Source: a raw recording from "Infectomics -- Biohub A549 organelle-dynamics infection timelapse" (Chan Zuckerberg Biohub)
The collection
Live A549 human lung adenocarcinoma cells carrying fluorescent reporters were filmed in 3D over time on Mantis, a combined label-free and light-sheet microscope, in three conditions: uninfected (well B2), dengue virus at MOI 5 (B3) and Zika virus at MOI 5 (B4), 81 fields each. It was made to record cell and organelle dynamics during infection.

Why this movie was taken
It is one field of the Zika well, not chosen for what it shows; it may be uneventful. Left panel: fluorescence, green = CAAX-mScarlet (plasma membrane), magenta = H2B-IFP (nucleus). Right panel: label-free phase of the same field, one plane. No channel reports which cells are infected. 11 frames, 120 min apart, from 5 h to 25 h after infection (taking the archive's 'hours post perturbation' as the first frame); 0.260 µm per pixel. Fluorescence is a projection that may not span the cells' whole depth, shown with gamma 0.7 and fixed contrast; the brightest parts can saturate. Bleaching, drift and focus are not corrected. Fields of one well can overlap, so they are not independent replicates.

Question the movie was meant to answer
What, if anything, changes in the shape, membrane, nuclei, number and position of the cells between 5 and 25 h after Zika virus was added?

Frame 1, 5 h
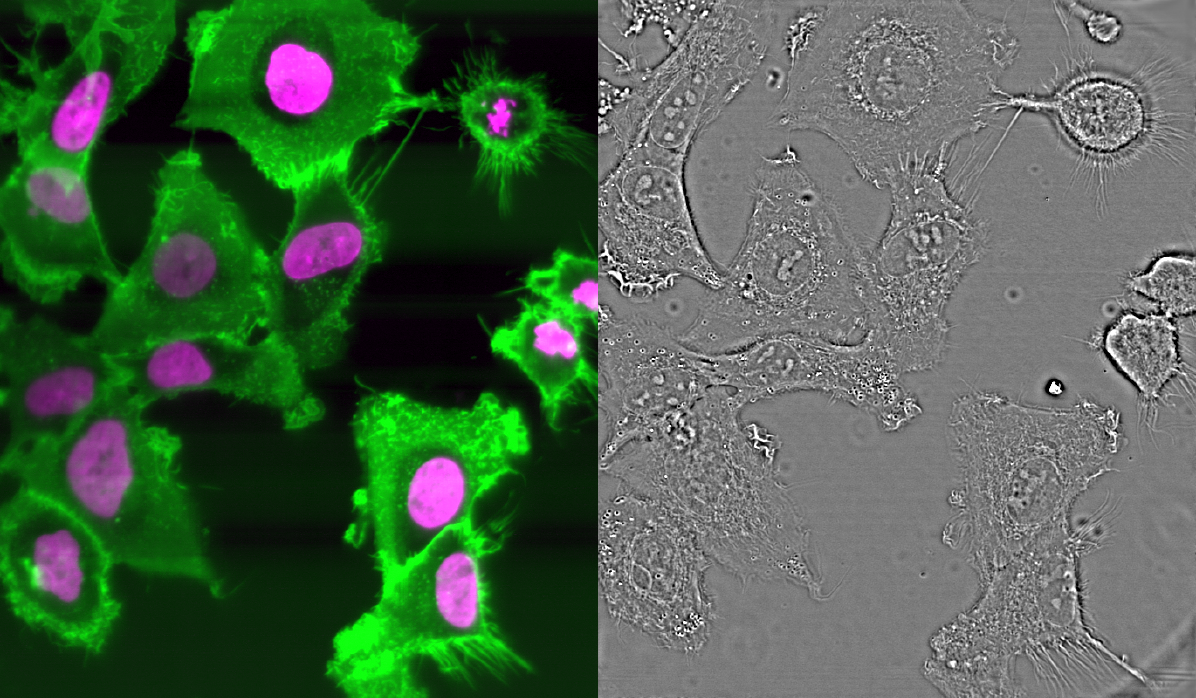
These A549 cells are lung carcinoma epithelial cells that spread on the substrate, crawl with actin-driven ruffles and round up to divide. CAAX-mScarlet is lipid-anchored to the inner face of the plasma membrane, so it reports the cell outline and protrusions, while H2B-IFP sits in nucleosomes and reports chromatin. Zika is known to enter by endocytosis and replicate on remodelled ER around the nucleus. At 5 h an infected cell would probably be at an early stage of replication, and the movie asks whether shape, division or survival changes later. Nothing here shows which cells are infected.

The population looks adherent and proliferating. About fourteen nuclei share a subconfluent field, and most cells are flat, with smooth oval nuclei and nucleoli visible in phase. Membrane ruffles at several free edges suggest active motility, and the fine fibres trailing from the lowest cell are probably retraction fibres left as its margin withdrew. One cell has rounded up, with clumped, condensed chromatin and radiating fibres that hold it to the substrate, so it is most likely in mitosis. Two small neighbours at the field's edge have compact, lobed chromatin and may be daughters just out of division. Uneven H2B brightness probably reflects differing reporter expression. No clear cytopathic effect is visible yet.

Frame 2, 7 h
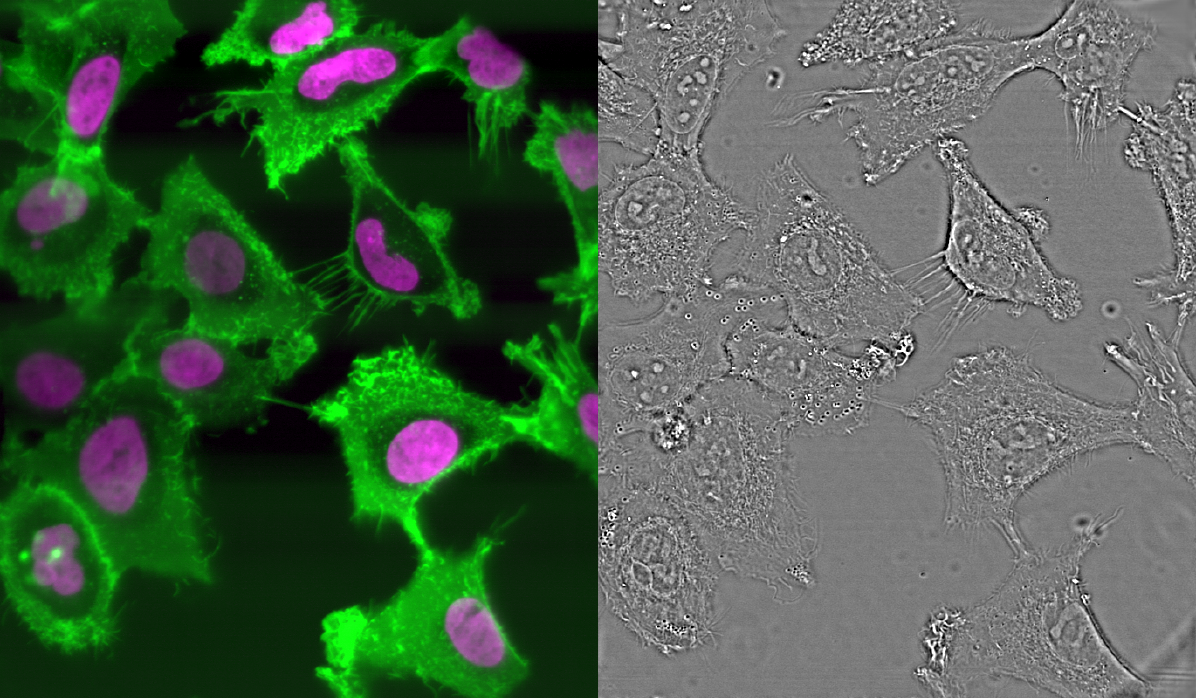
The cells are crawling, re-spreading and dividing rather than dying. The large spread cell near the top, which had by far the brightest H2B and faint nucleoli at 5 h, has been replaced by two cells with equally bright elongated nuclei and a CAAX border between them, so it most likely divided in this interval. The compact pair with lobed chromatin has separated and flattened, and its H2B signal is dimmer and smoother, which supports the earlier reading that they were fresh daughters now decondensing their chromatin. The rounded mitotic cell is gone and a small spread cell with a lobed interphase nucleus lies near its site, so it probably divided too. The two-hour gap hides both divisions, and cells may have crossed the field's edge, so fifteen nuclei instead of fourteen is weak evidence of growth.

The cell below that group has probably moved about 16 µm into the gap, with membrane ruffles on its advancing side and retraction fibres behind. Its nucleus is now kidney-shaped. A Zika replication site could indent a nucleus, but cytoskeletal forces in a narrowing, migrating cell explain this as well. The lower pair has pulled apart, leaving a thin membrane bridge. I see no clear cytopathic effect.

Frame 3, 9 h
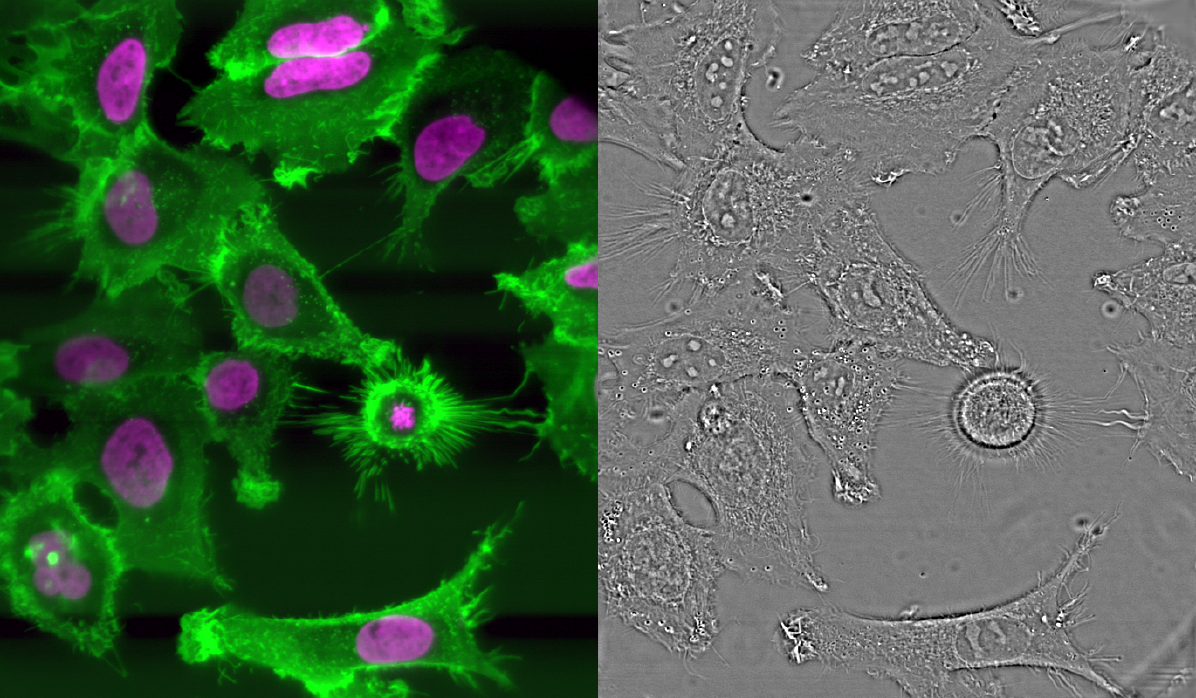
The central cell has entered mitosis since 7 h, so at least this cell is still cycling. It has changed from spread to a smooth sphere whose H2B forms a small rosette of condensed chromatin, most likely prometaphase. The set holds only about a seventh of the H2B signal of the 7 h nucleus, probably because the projection catches only part of a tall cell. Apoptotic shrinkage is less likely, as I see no blebs or chromatin fragments. As its cortex stiffened and most adhesions released, the cell probably left the CAAX-rich retraction fibres that surround it, which normally guide re-spreading.

Its membrane bridge to the lower cell is gone. That neighbour has become long and polarised, its nucleus shifting about 21 µm toward a ruffling end. The kidney-shaped nucleus is no longer recognisable. A cell with an oval nucleus about 33 µm away trails long fibres back toward its old site and is probably the same cell, which favours reversible mechanical deformation, though identity is uncertain after this much movement. The lowest cell at the opposite edge keeps a multilobed nucleus, possibly from an earlier faulty division or an infection effect. There is still no clear cytopathic effect.

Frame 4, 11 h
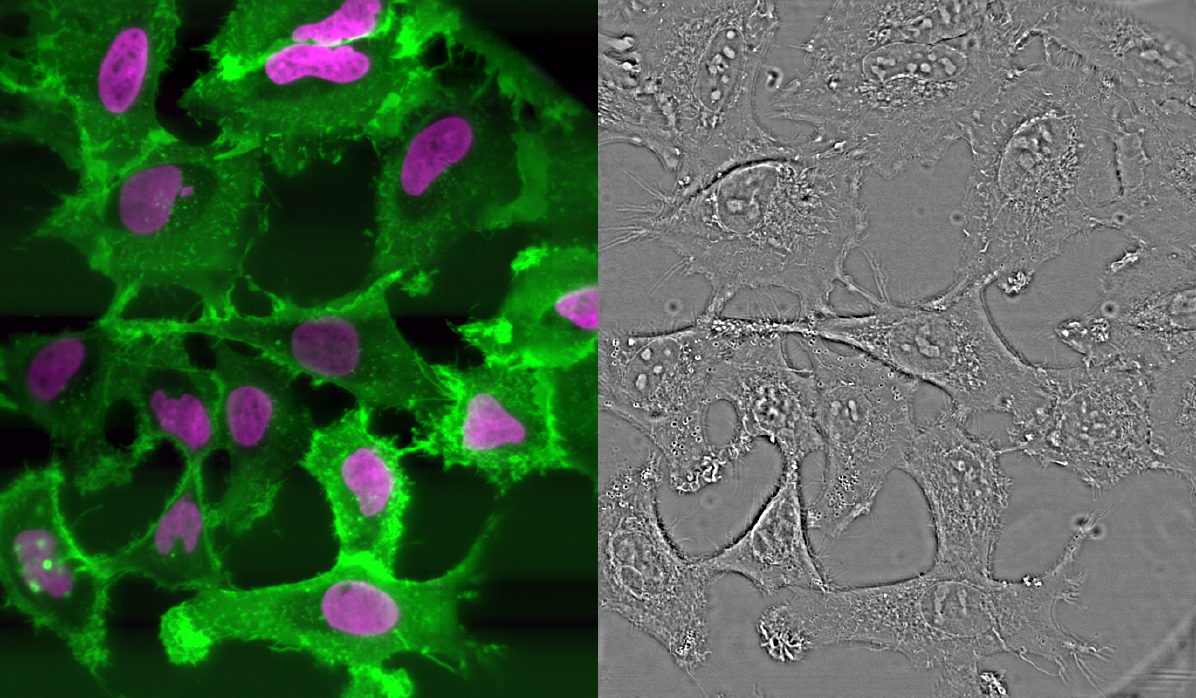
The rounded cell has most likely completed mitosis, and a second cell has probably divided as well, so at least some of this population is still cycling. Where the sphere stood, two spread cells now lie about 35 µm apart, with similarly dense CAAX signal, many short protrusions, and irregular nuclei typical of recently reassembled envelopes. Their H2B signals are nearly equal and together match the 7 h parent nucleus, which supports sisterhood and prometaphase over apoptosis at 9 h. One daughter already abuts the polarised lower cell, where overlapping membranes probably raise the CAAX signal.

To their left, the broad cell with the large nucleus has been replaced by two smaller cells with notched nuclei, joined by a narrow strand. They are probably its daughters, as their summed H2B also equals the parent's, though rounding and cleavage fell within the two-hour gap.

The central cell moved about 20 µm into vacated space, trailing a long tail. One upper nucleus has a small H2B-positive body beside it. A similar body lay next to what is probably the same nucleus at 5 and 7 h, so it is most likely a lasting micronucleus that was hidden at 9 h, and it points to an older segregation error. The multilobed cell persists with several bright internal membrane spots, which are not specific to infection. I see no clear cytopathic effect.

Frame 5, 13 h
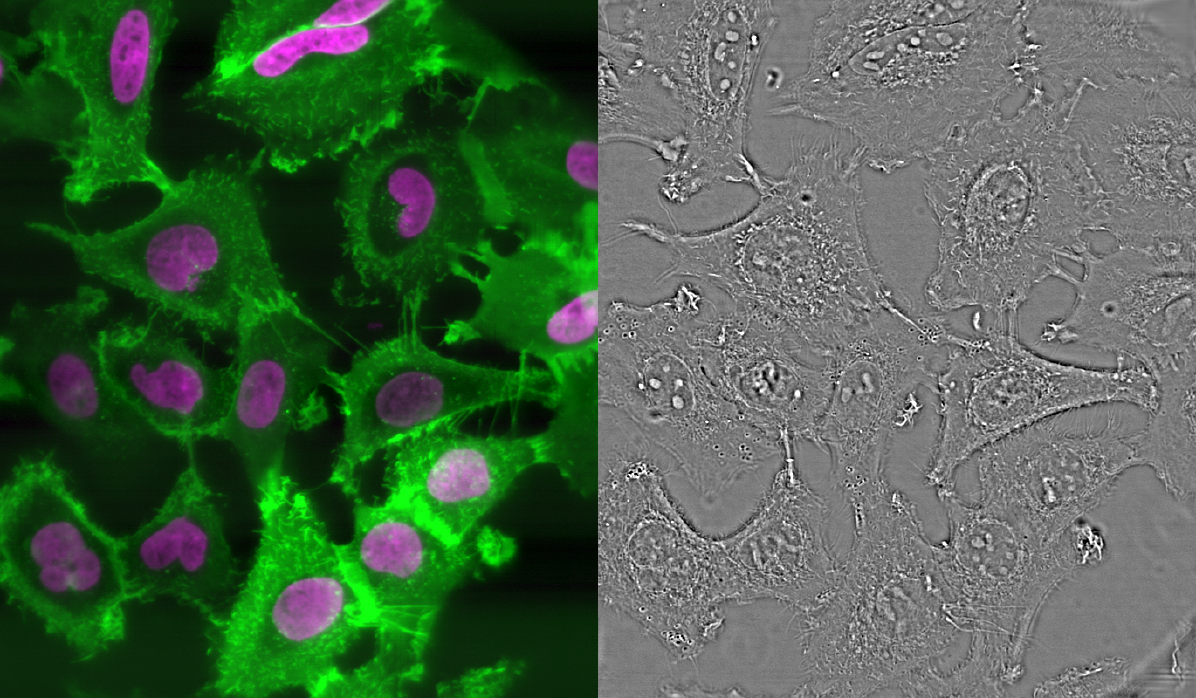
The cells spent this interval migrating and rearranging contacts, with no mitotic figure visible. The probable daughters of the 9 h sphere now have rounder, smoother nuclei, as expected in early G1 as the envelope and chromatin relax. They lie about 26 µm apart in a chain with the lower cell, which has probably repolarised from lying along the field's edge to ruffling up into the gap. Intense CAAX bands between them suggest overlapping, ruffled margins, where membranes stack.

The central cell has retracted its long tail and moved about 25 µm, which needs turnover of its rear adhesions. Fine fibres link it to neighbours. The upper nucleus with the small H2B body is now notched, and the body lies in the notch.

An upper-right nucleus has gone from oval to kidney-shaped, curving around a perinuclear zone. In other human cells Zika builds a large ring-shaped ER compartment beside the nucleus, with the centrosome in its core (PMC13517270), and this could indent it, but so can the ordinary centrosome-Golgi region or contraction. The multilobed nucleus persists, though the spots over it have faded. The two additional nuclei sit at the field's edges, so they suggest entry. I see no death.

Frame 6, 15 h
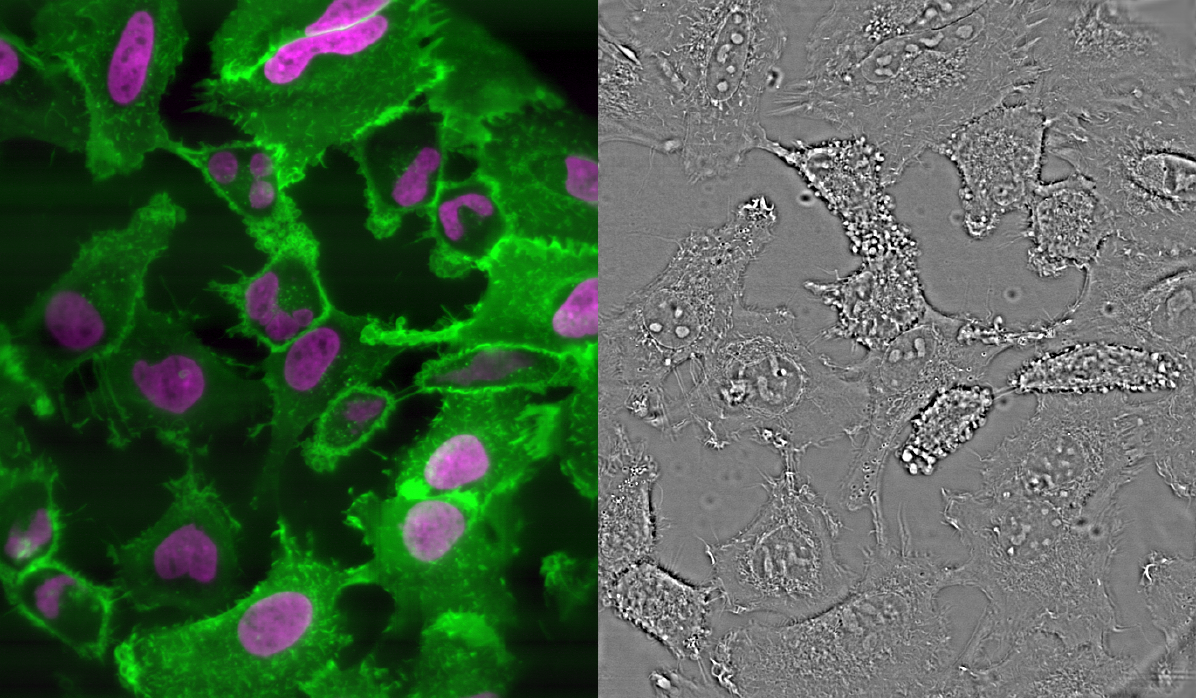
Four cells have most likely divided since 13 h, so much of this population is still cycling at 15 h. In four places one spread cell has been replaced by two compact ones: the notched cell near the top, its kidney-nucleus neighbour, the dim-H2B central cell and the multilobed cell at the left edge. The central pair inherits its parent's dim H2B, stays joined by a thin strand and lies about 34 µm apart, which supports sisterhood. Their thick, granular bodies with CAAX-rich rims fit cells that have not fully re-spread, though early cytopathic contraction could add to this look.

Several new nuclei are curved or lobed, as when envelopes reform around chromosomes clustered near a spindle pole. This weakens infection as the explanation for nuclear indentation. One upper daughter contains three separate H2B bodies, suggesting missegregation; its chromatin is not brightly condensed, so apoptosis is less likely. Its probable parent already carried a small H2B body beside its nucleus, so chromosome instability may predate any viral effect here. Four divisions in two hours is many, but may be chance. Neighbours extend protrusions into the vacated space.

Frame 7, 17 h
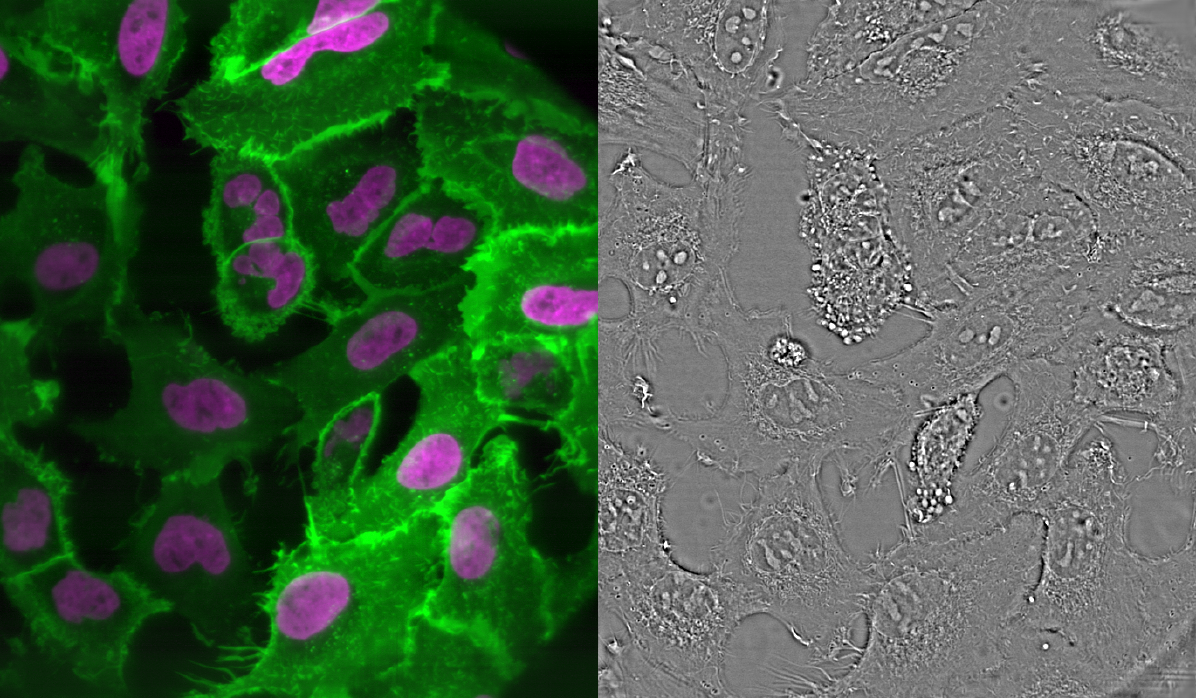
Most of the 15 h daughters are now re-spreading, so their compactness was probably post-mitotic rather than early cytopathic contraction. The upper-right and left-edge pairs have flattened, lost much of their granular phase texture and regained broad, thin margins, as expected when new adhesions form in G1.

The other two pairs lag. The upper pair has drawn together, its nuclei closing from about 35 to 19 µm, into one thick, granular mass. A CAAX boundary still separates the cells, so fusion is unlikely. The three H2B bodies reported at 15 h now look like touching lobes, so they may be parts of one lobed nucleus, but a tiny H2B body lies beside the lower sister, so a segregation error remains possible. The dim-H2B sisters have lost their thin strand, probably by abscission or breakage. One has broadened; the other remains narrow, with an irregular nucleus and bleb-like surface bulges. Slow re-spreading, crowding or early injury could explain this, and infection cannot be assigned.

Elsewhere, cells extend into gaps, leaving retraction fibres. I see no mitotic figure or clear death.

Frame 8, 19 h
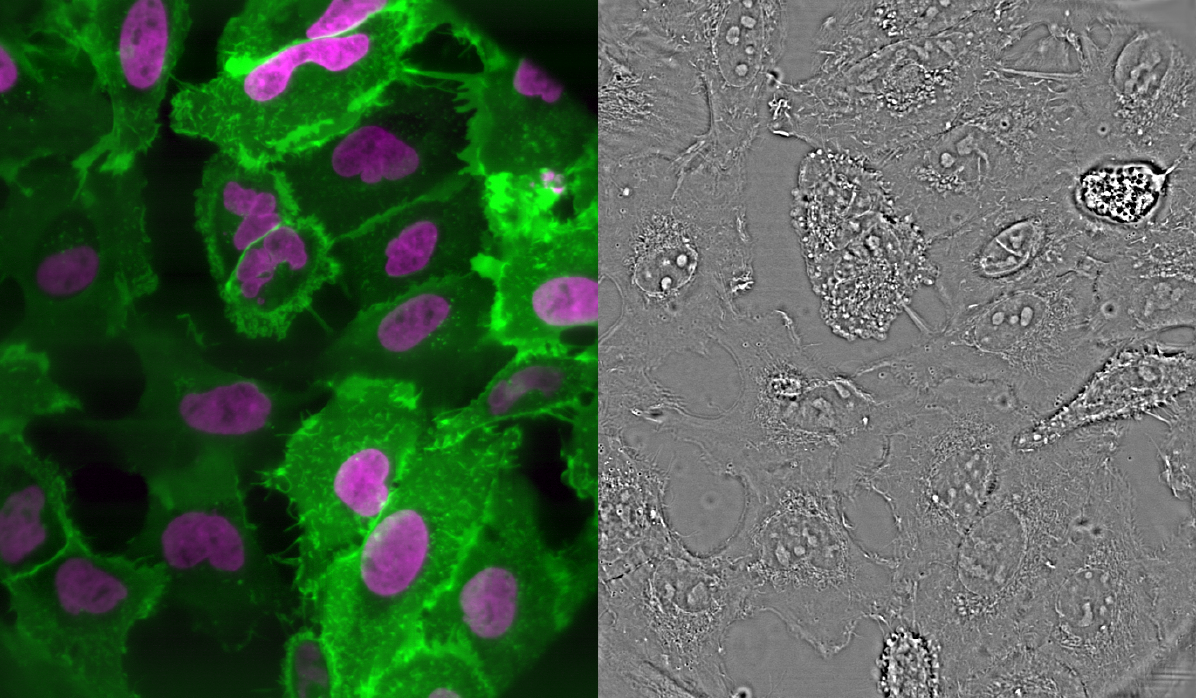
The field now probably shows its first death. Near the field's edge, a shrunken cell packed with dark-rimmed vesicles lies among clumped CAAX-rich membrane, with small bright H2B fragments. This fits late apoptosis, in which caspases drive blebbing and nuclear breakup; mitosis is less likely, as it should keep a smooth cortex and coherent chromosomes. The dying cell is most likely the flat one seen at 17 h, because the fragments lie within about 5 µm of its former nucleus. The other nucleus higher up was already there at 17 h, at the limit of the fluorescent field, so it is a neighbour. A smoothly spread cell with an intact nucleus can therefore collapse within two hours. One death cannot be attributed to Zika.

The upper granular pair remains compact about four hours after its likely division, so ordinary re-spreading now explains it less well. The sisters still have ruffling margins and a CAAX boundary, but their nuclei are deeply lobed; a faulty division or infection-related stress are both possible. The adjacent bilobed daughter nucleus, in contrast, has become oval.

One dim-H2B cell is now long and tapered. Its narrow sister has left its site and may be the granular cell about 60 µm below, while brighter neighbours have filled the space.

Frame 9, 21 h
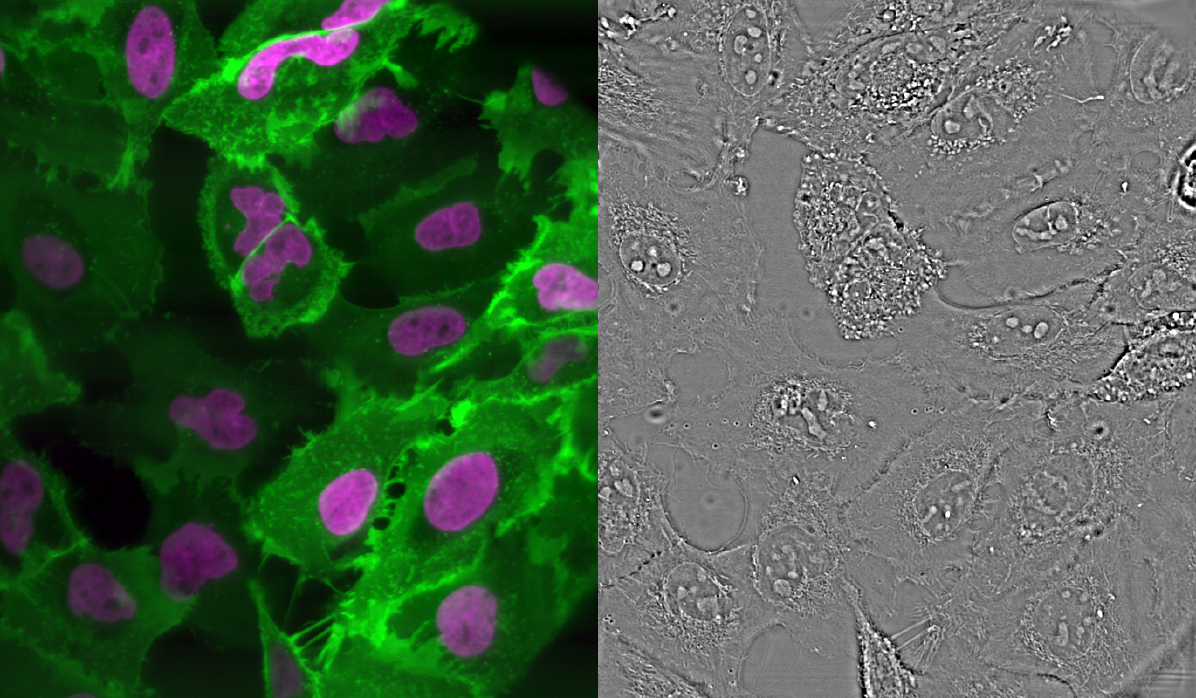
The dead cell is probably being displaced while its living neighbours keep migrating. The CAAX-rich clump and H2B fragments have left its 19 h site, and a dark-rimmed body now sits at the field's edge, about 16 µm away. That fits a loosely attached corpse being pushed or floating aside, though its identity is uncertain. I see no new death or mitotic figure.

The two CAAX-bright lower cells are separating. One nucleus has moved about 24 µm, and their tight border has opened into gaps spanned by membrane strands, probably surviving adhesions under tension. The left nucleus has lost its notch, again favouring reversible deformation. The broad central cell shows the opposite: its oval nucleus has become lobed while the cell stayed flat and did not divide, so post-mitotic reassembly cannot explain this change. Mechanical load or a perinuclear compartment could. Below, the granular cell has narrowed into a spindle, with taut fibres linking it to its neighbour.

The upper pair remains compact, granular and deeply lobed about six hours after its likely division. Such persistence favours a lasting defect over slow re-spreading, but the CAAX boundary is intact and Zika cannot be assigned as the cause.

